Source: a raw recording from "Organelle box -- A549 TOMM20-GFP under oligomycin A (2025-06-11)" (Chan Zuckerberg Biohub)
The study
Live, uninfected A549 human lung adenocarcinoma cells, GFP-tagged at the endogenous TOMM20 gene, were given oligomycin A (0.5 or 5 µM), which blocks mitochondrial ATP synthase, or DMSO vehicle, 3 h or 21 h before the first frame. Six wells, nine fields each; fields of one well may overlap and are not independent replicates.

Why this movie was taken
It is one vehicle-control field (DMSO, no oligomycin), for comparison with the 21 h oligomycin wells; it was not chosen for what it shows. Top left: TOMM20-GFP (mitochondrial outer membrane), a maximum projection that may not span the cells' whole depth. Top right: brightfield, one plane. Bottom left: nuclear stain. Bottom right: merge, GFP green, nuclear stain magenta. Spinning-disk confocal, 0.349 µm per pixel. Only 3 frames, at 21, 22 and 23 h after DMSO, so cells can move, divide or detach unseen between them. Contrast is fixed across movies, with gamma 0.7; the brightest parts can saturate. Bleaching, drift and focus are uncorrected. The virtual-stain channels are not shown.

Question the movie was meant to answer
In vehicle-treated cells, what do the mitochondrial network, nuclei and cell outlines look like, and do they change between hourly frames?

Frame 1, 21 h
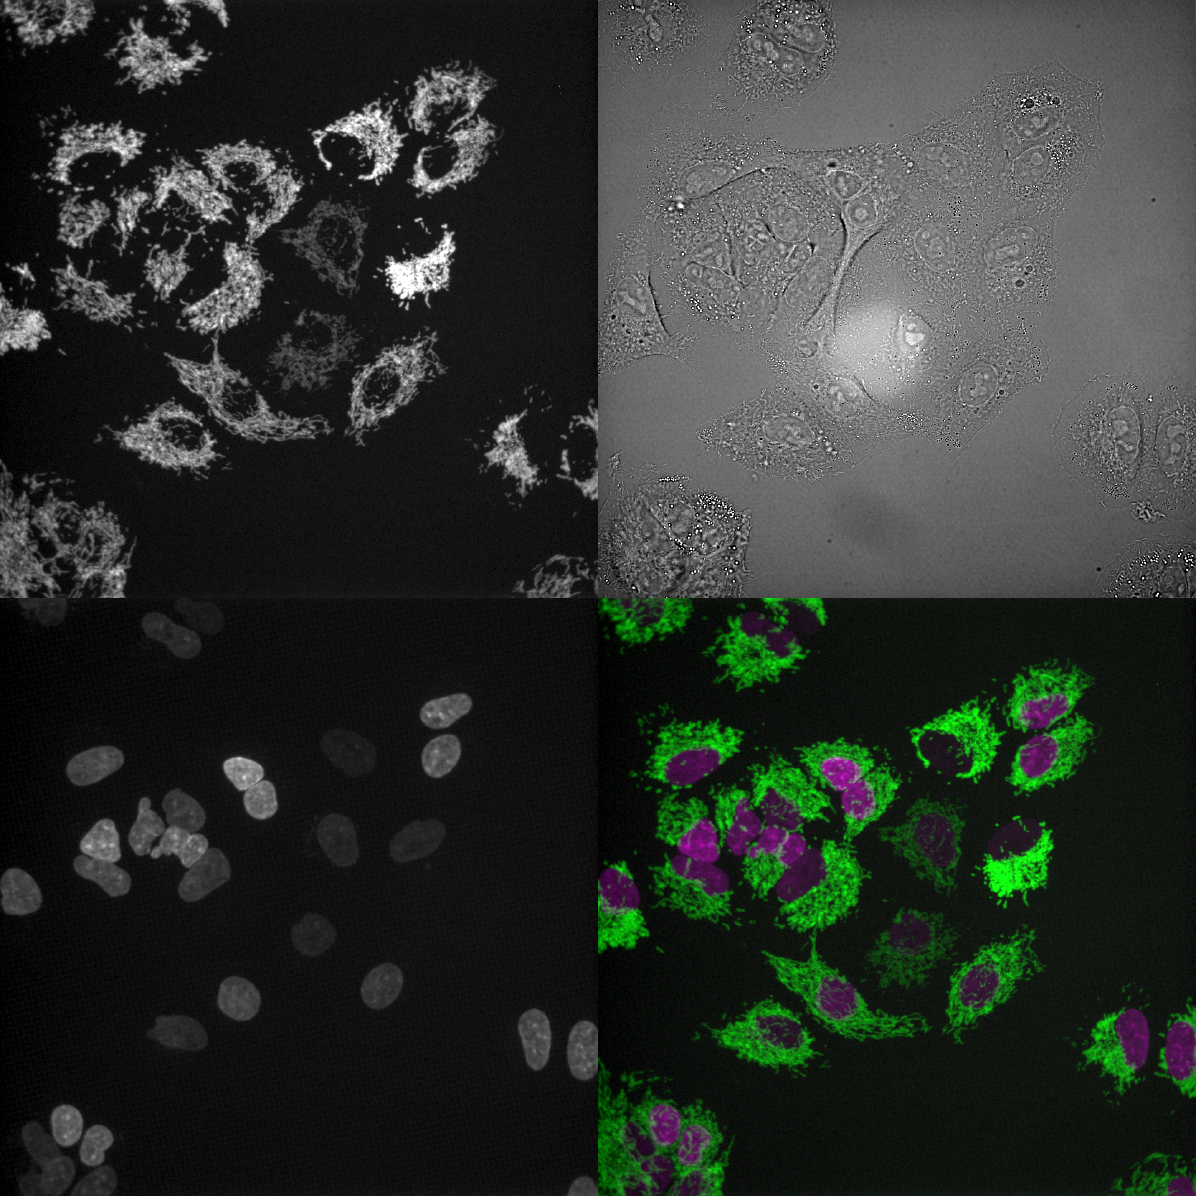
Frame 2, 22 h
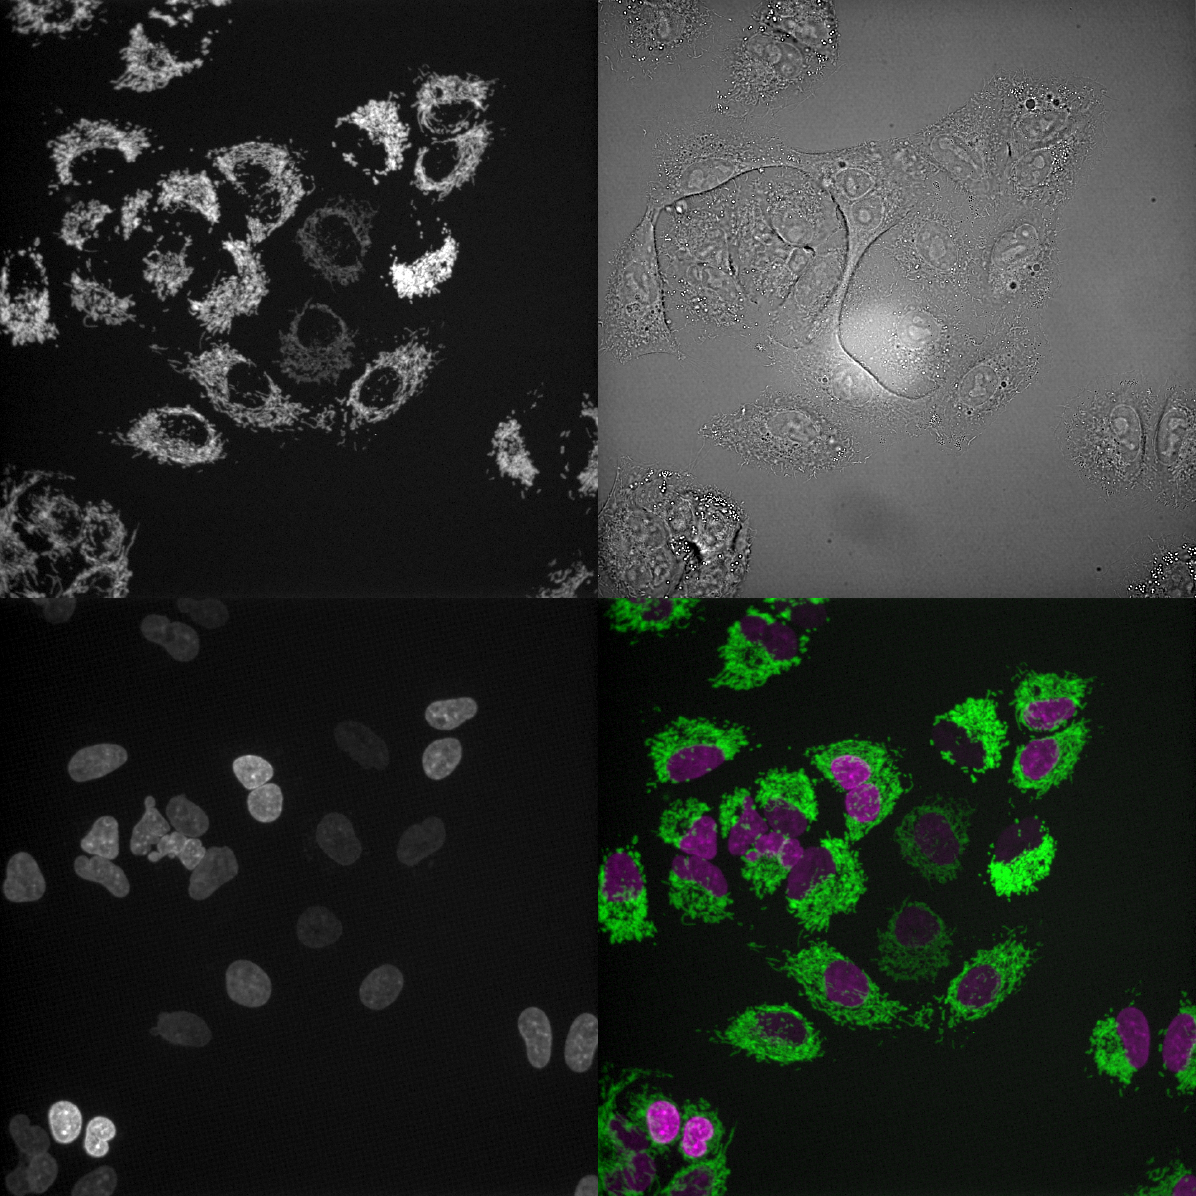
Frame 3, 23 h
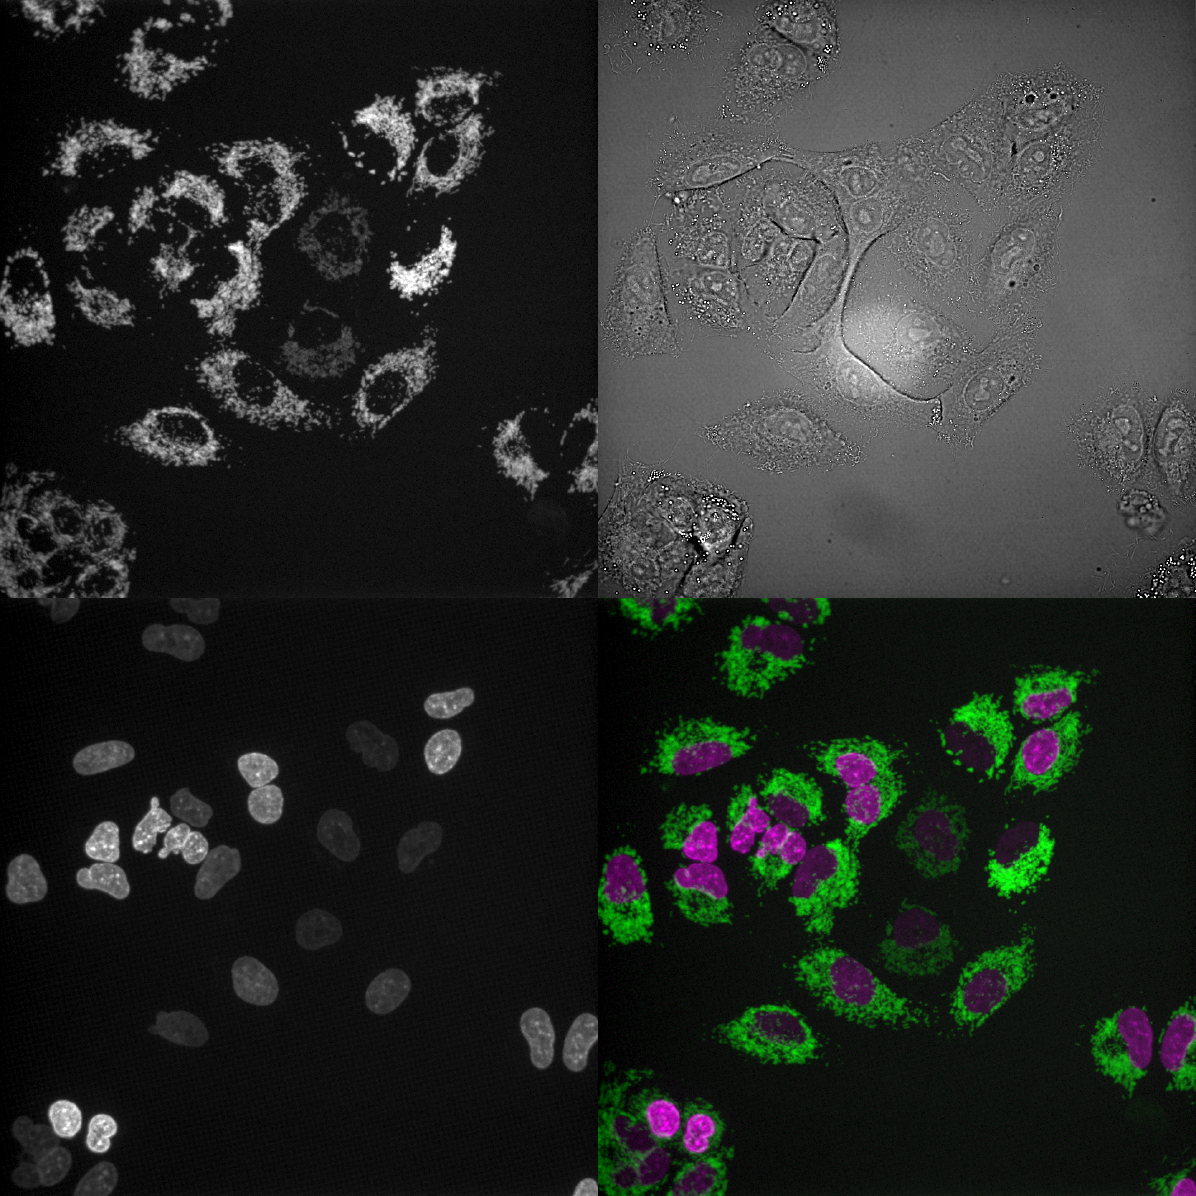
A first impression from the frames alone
Nuclear staining rises cell by cell and in neighbours, as if a dye barrier fails locally. Seen: two adjacent nuclei in the lower-left cluster brighten strongly by 22 h and stay bright. Four island nuclei and a few others brighten by 23 h, while nuclei touching or next to them, including two in the island, stay dim. Earlier notes record that total signal rises without loss of area. Established: live DNA dyes are limited by membrane entry and by efflux transporters. Inference: a gradual session-wide drift in dye or focus would brighten all nuclei together. The patchy, neighbour-grouped, apparently lasting rise fits a local change in permeability, efflux or chromatin accessibility better, possibly an early injury state before any nuclear breakup. With hourly frames, whether the rise is abrupt is unknown.

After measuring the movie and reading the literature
Nuclei suddenly stain brighter, cell by cell
In 56 of 266 one-hour steps followed in six movies (7 of 39 in this one), a nucleus gained more than half again in DNA-stain signal while others nearby often did not; stressed cells failing to keep the dye out is the likeliest cause, but no test of that cause could be run here.

What cannot be decided comes first. The cause was not tested: there is no impermeant dye, efflux inhibitor, histone reporter, z-stack or unilluminated control. The one available test of an early injury state was negative: a stain jump did not predict later change in cell texture (p=0.53) or nuclear area (p=0.41).

The brightening itself is real. In this vehicle field 7 of 39 tracked one-hour steps exceeded 1.5-fold; over six movies 56 of 266 did. Two lower-left nuclei rose 2.3- and 2.8-fold by 22 h while the other 15 away from the edge stayed within 0.87-1.12, and the pair held that level at 23 h. Island nuclei then rose 1.9-2.5-fold beside a neighbour at 1.03-fold. A small field-wide rise lies beneath the second step. Background and saturation do not explain the jumps.

Could the imaging have produced it? The GFP panel is a maximum projection; whether the nuclear panel is one is not stated. Compaction or a change in height could brighten either. Against this as the whole cause, 24 of 56 jumpers kept area within 10% and still gained 1.3-4.5-fold in integrated signal; 32 of 56 did not keep area. Edges were slightly blunter before the jump, so focus may contribute. Hourly sampling hides whether the rise is abrupt.

All five other movies contain the event, though two vehicle sister fields show only 1/33 and 3/45. No step fell below 0.67, and 18 of 18 early jumpers stayed above baseline an hour later, three dipping slightly. One well per condition rules out a drug claim.

Neighbour grouping is not significant in this movie (p=0.26, 0.58). Pooled, nuclei within 23 um change alike (p=0.0004), but the seven closest vehicle pairs do not (p=0.73). Neighbours share baseline stain, so lineage or micro-environment may suffice.

Larger rises weakly accompany rougher cells (rho 0.21) and smaller nuclei (rho -0.29), and in wells 2, 3 and 4 bright-stained cells are seen rounding or blebbing (uncounted). GFP change does not follow the stain, and mitochondria look more punctate in bright and dim cells alike. Loss of dye exclusion in stressed cells is the likeliest reading, about 0.6; chromatin compaction remains a live rival.

The record has no paper and does not name the dye. The nearest opened work shows that cells lacking a dye barrier take up Hoechst at once (PMC2247179); A549 cells vary in Hoechst efflux (PMC5113006). What is left as new is only the tracked, hour-scale description in attached cells. Minute-scale z-stacks with those missing controls would decide.

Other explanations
1) Chromatin compaction, height change or more accessible DNA, about 0.25: FOR, 32 of 56 jumpers changed area by more than 10%, stain rise tracks smaller area (rho -0.29), and 3 h DMSO jumpers have median area x0.70; AGAINST, 24 of 56 rose x1.32-4.45 in integrated signal with area within 10%. Not excluded without z-stacks. 2) Pure efflux loss without injury, about 0.15 (a subset of the best explanation): FOR, variable efflux is known in A549 and baseline is alike in neighbours (p=0.0002 at 35-65 px); AGAINST, some link to morphology; influx and efflux cannot be separated. 3) Focus, drift or projection as the main cause, about 0.05: background and dim nuclei stable, chromocentres resolved before and after, GFP not brighter; but edges were slightly blunter before, and whether the nuclear channel is a projection or one plane is not stated. 4) Field-wide loading or illumination: a real small background (lower quartile x1.08 in main at 22->23 h; x1.31 in well 2 at 21->22 h) that cannot give x2-3 beside x1.03. 5) DNA synthesis, <0.03: too fast (established knowledge). 6) Segmentation or linking errors: excluded by eye for the named nuclei, possible for some of the 56. 7) For neighbour likeness: shared lineage, density or local medium, fully possible and untested.

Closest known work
NEAREST, opened at passages: PMC2247179, flow cytometry of Hoechst 33342 uptake in lung cancer lines: cells without a dye barrier stain at once (<1 min), take propidium iodide and are called non-viable; verapamil raises nuclear binding within 2 min in a resistant line. Same: barrier loss raises nuclear Hoechst, fast. Differs: suspension, no tracking, no neighbours. LEFT AS NEW: only the description that, in attached A549 cells tracked hourly, the rise is selective, lasting over one further hour, and alike in close neighbours when six movies are pooled. Others opened: PMC5113006, A549 side population dynamic (about 2-20%) and ABCG2-linked; flow snapshots and a model, not time-lapse. PMC6123973, live integrated Hoechst fluctuates marginally through efflux; dye and light toxicity stated; no 2-3-fold jumps in the passages read. PMC3599614, hourly Hoechst imaging of dying neurons: condensation and PI status, no stain jump in the passages read. PMC11468280, 57 nM Hoechst slows proliferation; phototoxicity not excluded at higher magnification. Not opened: PMC2234429, PMC6000669 (A549 side population, abstracts). Lalande 1981 (Hoechst as permeability probe) seen only as a reference in a check.

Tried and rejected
Lead-lag tests negative both ways: jump then brightfield (p=0.53) or area (p=0.41); brightfield change then jump (rho 0.02, p=0.87); successive stain changes unrelated (rho -0.13, p=0.17). Baseline GFP (rho -0.08, p=0.21) and brightfield texture (rho 0.05, p=0.46) do not predict the rise; GFP change does not track it (rho -0.10, p=0.11). Baseline stain relates inconsistently, from rho 0.53 to -0.70. Neighbour test per movie and step: 1 of 12 below p=0.05 (well 3, 22->23 h, p=0.015); closest DMSO pairs p=0.73. Fitted edge width was invalid in jumpers, replaced by edge gradient. Drug comparison rejected: one well per condition. The last search, on stain rise before membrane rupture, was refused (quota), so the literature check is incomplete on that point.

